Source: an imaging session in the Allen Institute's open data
# One picture raises the activity of half the inhibitory cells in a patch of visual cortex

A running mouse watched eight natural pictures flash on a screen. Seven of them kept the inhibitory neurons of its primary visual cortex (V1) at broadly similar average levels. The eighth gave one of the weakest flash responses, yet as it repeated, half of those neurons climbed, on average to more than twice their usual calcium signal, and stayed there. A small, mostly deep group sank at the same time. An empty grey screen did much the same thing. For this piece of cortex, the picture seems to have counted as almost no picture, and many inhibitory cells seem most active when there is little to see.

The session held two more surprises. The inhibitory population signalled a change of picture just as strongly when the mouse ignored it as when it responded. And water brought no surge of activity: most cells quietened when the mouse braked to lick, and stayed quiet for longer if it drank.

## The circuit and the experiment

Cortical inhibition comes from several families of cells. From other work, parvalbumin (PV) cells pool local excitation and inhibit the bodies of pyramidal neurons. Somatostatin (SST) cells inhibit dendrites and many other interneurons. Vasoactive intestinal peptide (VIP) cells, common in the upper layers, mainly inhibit SST cells. Layer 1 has further types of its own. VIP and SST cells oppose each other and prefer opposite inputs: weak contrast drives VIP cells, while strong contrast drives SST cells and suppresses VIP cells (Millman et al., 2020, eLife).

In this four-month-old female mouse, inhibitory neurons of all families expressed the calcium indicator jGCaMP8s. The families cannot be told apart here, so every family name attached to a group below is a guess. Eight planes, each 400 µm wide and lying 39 to 333 µm deep, were imaged about 11 times a second for an hour. They span layer 1, layer 2/3 and probably the top of layer 4, and gave 430 active cell bodies. Activity is given as the percentage rise in fluorescence over baseline (ΔF/F), or in units of each cell's own standard deviation (SD).

A picture appeared for 0.25 s, followed by 0.5 s of grey, and repeated in a block until another replaced it. A lick within 0.75 s of the change earned water. There were 290 changes and no omitted flashes. The pictures are named here by their numbers in the Allen set; their content was not available.

The mouse was still in training. It scored on 36% of 285 test changes and licked on 7 of 42 sham changes. It ran for 81% of the time, typically near 36 cm/s, and usually stopped before licking. Stopping took time: 47 of its 182 misses were licks that came just too late.

## 1. Picture 62 shifts the balance of inhibition for as long as it repeats

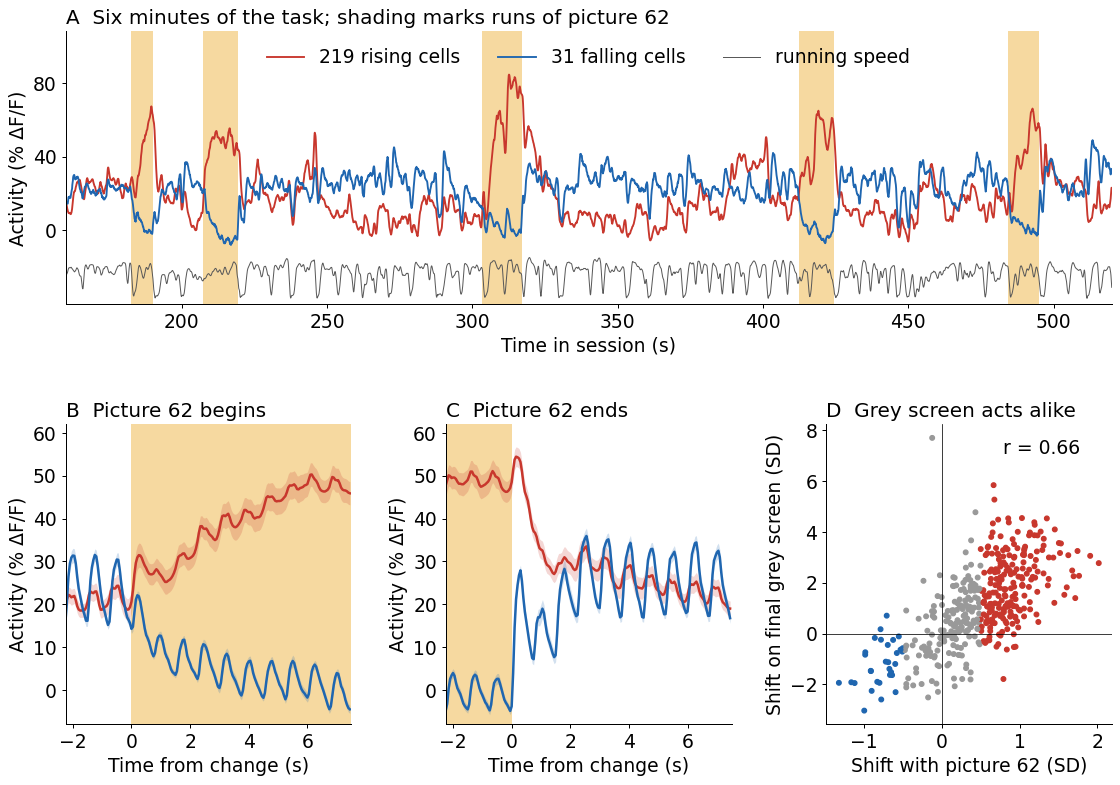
From the seventh flash of a block onward, picture 62 held 219 cells (51%) more than half an SD above their level with the other pictures. It held 31 cells (7%) as far below. No other picture raised more than 54 cells, and shuffled picture labels rarely raised more than five. Only the rise was exceptional in number, since pictures 65 and 69 each lowered more cells than picture 62 did. Its "rising" and "falling" cells are the two ends of a continuum.

Measured on blocks not used to pick them, the rising cells went from 20% to 47% ΔF/F and the falling cells from 24% to zero. The rising group exceeded its usual level in 34 of the 36 blocks of picture 62, and the falling group was low in all 36. The rise was as large in the grey gaps as over the whole cycle, so it was a change in standing activity.

The groups favoured different depths. Rising cells made up 62% of the population between 92 and 178 µm, but 26% at 333 µm. The two deepest planes held a quarter of all cells and 18 of the 31 falling cells.

The shift took seconds to develop (panels B and C). On average, the falling cells completed about two-thirds of their drop by the second flash. The rising cells needed about 2 s to get halfway and 5 to 6 s to level off, though their estimated firing neared its plateau by the fourth flash. Much of the early lag came from the mouse braking at the change, which lowers both groups. In the 12 blocks that it ran straight into, both were more than halfway by the second flash, so neither clearly led. When another picture took over, the falling cells recovered within three flashes. The rising cells lost more than half their excess by the second flash and the rest over about 5 s.

Running does not explain the sustained shift. The mouse averaged 32 cm/s with picture 62 and 29 to 35 cm/s with the others, and allowing for speed and licking left 217 cells above the threshold. Nor does stray light from the surrounding mesh of processes, the neuropil. It brightened by 4%, while rising cell bodies brightened by 12% and 29 of the 31 falling cells dimmed.

## 2. The shift resembles the response to an empty screen

Picture 62 was a poor stimulus for this patch. Each repeat lifted the average cell by 3.1% ΔF/F, against 3.6 to 7.2% for the other pictures. The falling cells were normally strong flash responders, and picture 62 gave them only half their usual response: 5.7%, against 10 to 14%.

When the task ended and the screen stayed grey, 205 of the 219 rising cells rose and 29 of the 31 falling cells fell. The rise was more than twice that with picture 62, but the pattern across cells was similar (correlation 0.66; panel D). No equally long stretch of the other pictures matched it better than 0.50. This was a single episode of under 20 s, however, and the grey period before the task matched less well (0.34).

One plausible mechanism is release from inhibition. Most pictures would drive the falling cells, perhaps SST cells, and these would hold down many other interneurons. A picture with little contrast in this part of the visual field would withdraw that drive. The depths fit, as does the known contrast tuning of VIP and SST cells. Half the population is more than VIP cells would normally supply, so several families probably take part.

Three observations limit this reading. First, picture 65 gave an average flash response just as small, within error, without causing a comparable rise. It did still drive the falling cells well, so their drive may be what matters. Second, with picture and speed held constant, the two groups did not alternate from moment to moment; they were slightly positively correlated (0.12). Third, the cells that rose with picture 62 also tended to swell together spontaneously, as they might with arousal. No pupil record was available, so an arousing effect of this picture remains possible.

Behavioural state did seem to set the size of the rise. In six blocks when the mouse stood still, it was 0.35 SD, against 0.88 SD during running. Running itself was not required, though. On the final grey screen, the rising cells climbed to about 80% ΔF/F before the mouse began to run.

## 3. Many superficial cells climb during the gap and are cut off by a repeated picture

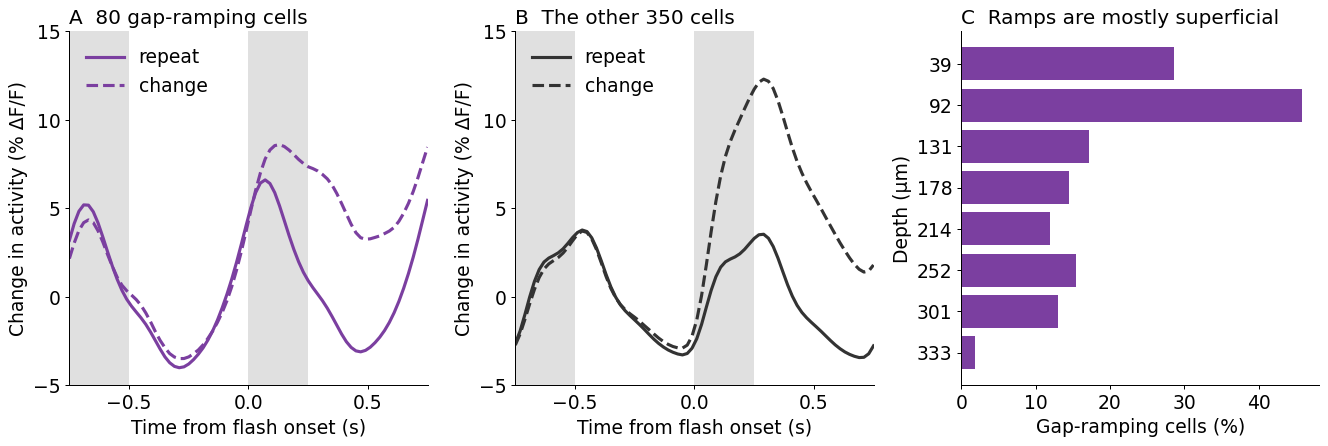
A faster opposition appeared within each flash cycle (grey bars mark flashes). Most cells rose with the picture and peaked about 0.25 s after its onset. But 80 cells (19%) began climbing during the grey gap and peaked within 0.1 s of onset. Of these, 51 then declined significantly while the picture was still on. Across the whole population, 70 cells (16%) declined during the flash. These counts include only effects visible both with and without subtracting the neuropil.

Ramping cells made up 40% of the two shallowest planes and 1 of 53 cells in the deepest. Neuropil may hide some deep ramps, since the subtracted signal alone gave a gentler gradient, from 50% to 21%. Fifty-five of the 80 (69%) were also rising cells under picture 62, against 51% of all cells. The ramp persisted when the mouse was slowing down, so it does not simply follow the small speed changes that accompany each flash. It shrank to about a fifth when the mouse stood still.

A changed picture did not cut these cells off in the same way. They stayed near their peak through the flash (panel A).

In well-trained mice, identified VIP cells ramp between familiar pictures and are suppressed by them, whereas novel pictures excite them (Garrett et al., 2020, eLife). Here a similar ramp was present in an animal that still performed poorly. The ramp may reflect anticipation, but recovery from the inhibition left by the last flash would be enough to produce it. With a fixed rhythm and no omissions, the two cannot be separated.

## 4. Inhibitory cells report changes that the mouse ignores

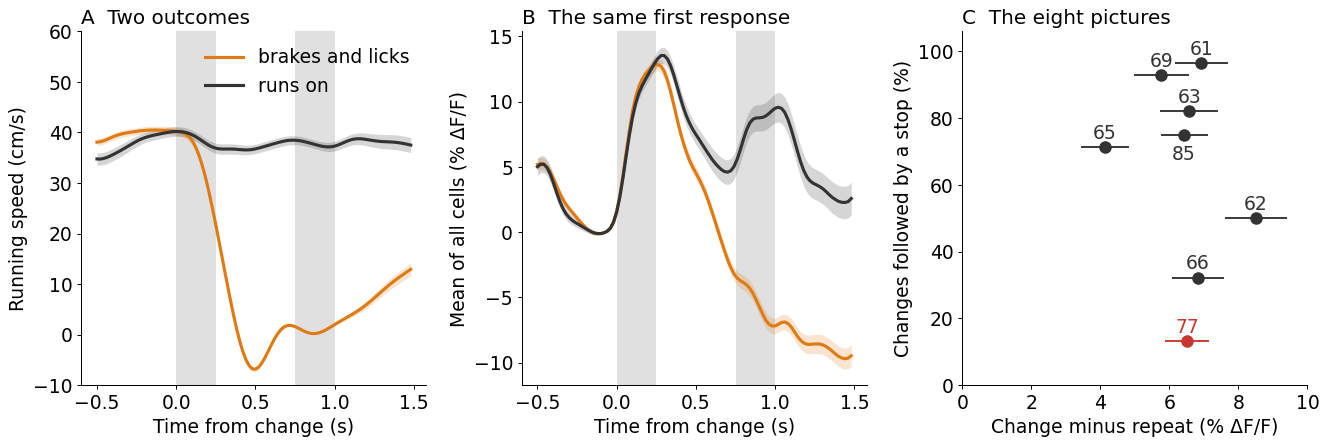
A changed picture evoked 2.3 times the response of the same picture repeated. This did not require any action. On 70 changes that the mouse ran straight through, 329 cells (77%) responded significantly more than to repeats and only two responded less. By the next flash, the extra response was gone. Rapid, picture-specific adaptation in the cells' excitatory inputs is the simplest explanation.

The size of this response said almost nothing about what the mouse would do. It averaged 11.4% ΔF/F on 138 changes followed by braking and licking, and 11.5% when the mouse ran on. The two traces separated only once braking was under way (panels A and B).

Picture 77 makes the point sharply. The mouse scored on just 1 of 35 changes to it. When running, it stopped for 4 of 30 such changes, compared with 27 of 28 changes to picture 61. Yet the two pictures produced nearly the same extra response, 6.5% and 6.9% (panel C). A readout of the first 0.16 s of activity, trained on the other seven pictures, ranked a change to picture 77 above a repeat 98% of the time.

There was a faint link to choice. For a given picture, stopping correlated weakly with that readout (0.16). This is marginal, given that several measures were tried.

The failure with picture 77 therefore did not come from a missing change signal in these cells. One guess is that, at this stage of learning, downstream circuits had linked only some pictures to licking. The mouse might also have relied on another part of the screen, or on excitatory cells that were not recorded.

## 5. Braking quietens most cells, and appears to shift the deep tissue

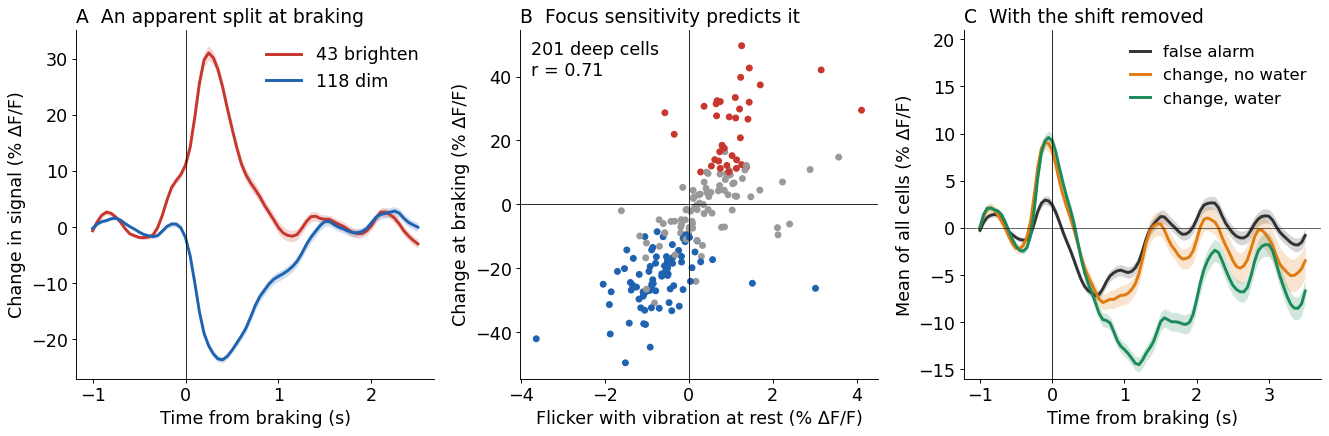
Sustained running raised activity in 92% of cells relative to rest, in line with the broad recruitment of interneurons by locomotion (Pakan et al., 2016, eLife). An abrupt stop briefly undid part of this. The mouse halved its speed about 0.27 s after a change and licked about 0.41 s after that. It also made 156 such stops to unchanged pictures, and these false alarms isolate the action from the change.

False alarms seemed to split the cells in two (panel A). In all, 118 cells (27%) dimmed by more than half an SD and 43 (10%) brightened by as much. Together they made up 58% of cells below 200 µm and 9% in the two shallowest planes.

Most of this split is probably movement of the tissue rather than firing. Throughout the session, even at rest, cells flickered by about 1% at a fixed 1.9 cycles a second, half brightening as the other half dimmed. A slight vibration of focus would do this to cells lying just above or just below the imaged plane. A deep cell's flicker at rest predicted its braking response (correlation 0.71; panel B). Of the 43 brightening cells, 41 flickered one way, and 101 of the 118 dimming cells flickered the other. The implied shift grew steadily with depth, as it might if the imaging window holds the surface still. Allowing for it removed three-quarters of the variation among deep cells and left only eight brightening cells. The same allowance barely altered the response to picture 62 or the gap ramps.

What remained was a broad, modest fall (panel C). On false alarms 83% of cells declined, and the population mean was lowest 0.6 s after braking. It fell by 7% ΔF/F, about a third of its level during running. The fall was as large in the shallow planes, which barely moved. It probably reflects the loss of an excitatory drive that accompanies running.

## 6. Reward mostly prolongs the fall

The mouse's slowness provided a natural comparison: 88 stops after a change earned water, and 50 similar stops did not. After water, the mouse stayed slow for 1.5 s from the first lick, against 0.5 s without it. Between 0.5 and 1.2 s after that lick, the population stood at 9% ΔF/F with water and 19% without. With the tissue shift allowed for, 71% of cells were significantly less active on rewarded trials and 4% were more active. These differences closely followed each cell's braking response (correlation 0.84), so the longer stop may account for them.

Reward activates most VIP cells across the cortex during early learning of an auditory task (Szadai et al., 2022, eLife). The most VIP-like cells here showed no such net activation. In the second or so after water arrived, 72 of the 80 ramping cells were below their level before the change. In a mouse that stops to drink, the loss of running drive may hide a reward signal.

## 7. Preferences hold steady, while the previous picture nudges the change response

Flash responses differed among pictures in 92% of cells. A typical cell's profile across the eight pictures correlated at 0.81 between the two half-hours. That is close to the 0.85 between interleaved blocks, and far above the 0.22 between different cells. The best picture stayed the same in 59% of cells, against 61% for interleaved blocks, so most apparent switching was noise. Response patterns from the first half identified 89% of repeated flashes during running in the second, where chance is one in eight.

This stability outlasted a change of state. The hit rate fell from 45% in the first 40 minutes to 19% afterwards. Mean activity during running doubled by the last ten minutes, though slow drift in the signal may have contributed. Fixed wiring probably sets the preferences, while state sets the overall level. A cell's preference does depend on the timescale considered. Only six cells gave their largest flash response to picture 62, but 220 reached their highest sustained level with it.

The preceding picture also mattered a little. During running, the identity of the new picture explained 16% of the variation in the population's change response. Adding the old picture raised that to 28%, where chance would give 18%. Adaptation to features that two pictures share could do this. The number of preceding repeats and a reward on the previous change had no detectable effect.

The state set by picture 62 left little trace once that picture had gone. During the first flash of the next picture, the rising cells still stood at 55% ΔF/F instead of 31%, and the falling cells at 22% instead of 38%. But this was probably mostly the lag of the calcium signal, since neither group's estimated firing differed detectably from that at other changes.

The mixture of inhibition in this patch thus depends on which picture is repeating, and a new picture quickly overrides it. If the falling cells do inhibit pyramidal dendrites, weak input would leave those dendrites more open for as long as it lasts. That prediction needs recordings from identified cell types and from the excitatory cells they control.

